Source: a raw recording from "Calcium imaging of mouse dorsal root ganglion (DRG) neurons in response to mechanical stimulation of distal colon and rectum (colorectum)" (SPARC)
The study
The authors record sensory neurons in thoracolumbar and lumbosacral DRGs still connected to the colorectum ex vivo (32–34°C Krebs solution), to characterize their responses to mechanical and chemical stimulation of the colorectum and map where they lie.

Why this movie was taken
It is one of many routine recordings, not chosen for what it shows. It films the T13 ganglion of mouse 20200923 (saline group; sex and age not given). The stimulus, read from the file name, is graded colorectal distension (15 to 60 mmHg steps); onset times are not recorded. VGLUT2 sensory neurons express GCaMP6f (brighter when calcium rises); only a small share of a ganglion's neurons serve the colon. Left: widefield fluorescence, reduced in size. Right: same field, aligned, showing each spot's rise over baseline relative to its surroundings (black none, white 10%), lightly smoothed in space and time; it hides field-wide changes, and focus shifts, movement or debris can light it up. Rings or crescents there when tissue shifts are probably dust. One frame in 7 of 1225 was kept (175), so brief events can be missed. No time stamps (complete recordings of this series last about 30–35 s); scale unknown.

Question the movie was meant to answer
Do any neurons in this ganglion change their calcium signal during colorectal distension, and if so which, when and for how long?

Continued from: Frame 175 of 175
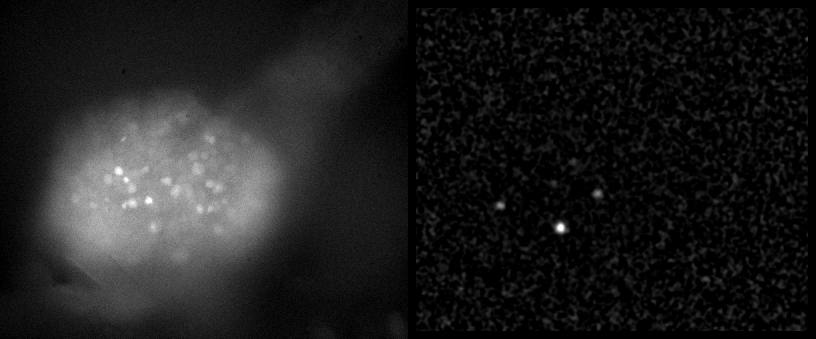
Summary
The T13 ganglion holds the cell bodies of sensory neurons. When stretch excites a colonic ending, spikes can travel to the soma and open voltage-gated calcium channels, and GCaMP6f brightens. Times assume a 30–35 s recording; sizes are brightness over the cell's surroundings.

For about the first 9 s no soma shows a convincing rise. At about 10 s one dim mid-ganglion neuron gives a brief transient of about 6% that clears in about 1.5–2 s. It fires again at 12–14 s and from then on waxes and wanes, reaching 18% at about 20 s and never returning to baseline; renewed spike bursts probably outpace clearance. A second dim neuron, nearer the folded margin, begins at roughly 20–21 s, climbs smoothly to nearly 29% by about 28 s, then falls by about a third before the end. A weaker third source, on the side away from the nerve trunk, begins at about the same time as the second, crests near 5–6% at about 22 and 25 s, and reaches nearly 10% in the last seconds. The bright somata stay quiet, so activity is sparse.

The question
Partly. Two neurons convincingly change their calcium signal, and a third probably does. The ganglion is quiet at frame 48. The first neuron gives a transient at frames 53–64, then stays active from frame 67 to the end (frames 73, 86, 109), about 20 s. The second rises from about frame 110, crests at 150–158 and is still raised at 175, at least 12 s. The third is weak from about frame 105, recedes and recovers (118, 133), and is clearest at 172. A possible fourth patch flickers to 4–5% near frames 110 and 122 while tissue shifts, so I do not count it. The three are still raised at the end, so durations are minimums. The movie cannot show that distension caused these changes: pressure timing is missing, no recovery after deflation is seen, and spontaneous firing remains possible.

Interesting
1. The first neuron's calcium crests every two to four seconds, with one longer gap. The waxing is clear; a true rhythm is not. Its ending may sense pressure changes or small contractions, or the cell may burst intrinsically. A closely related preparation was bathed in nifedipine to begin with (PMC6513768), which would make contractions the weaker idea if it was used here. Record pressure and colon diameter together; cutting the nerve would test intrinsic bursting.

2. The second neuron starts about 10 s after the first and loads in one smooth climb instead of bursts. The difference is clear in raw fluorescence. The cause is a guess: higher threshold, slower adaptation or another receptive field. In the related study pressure steps lasted 5 s, and high-threshold afferents answered only from 30 mmHg (PMC6513768); the second and third cells starting together might mark such a step. Repeat with timed steps and probe the colon locally.

3. Both convincing responders were dim at rest, while the brightest somata stayed silent. Bright cells may express more indicator, serve other targets or be stressed. Confidence is low with two cells. Retrograde tracing from the colon, plus high-potassium depolarization at the end, would show which cells are colonic and able to respond.

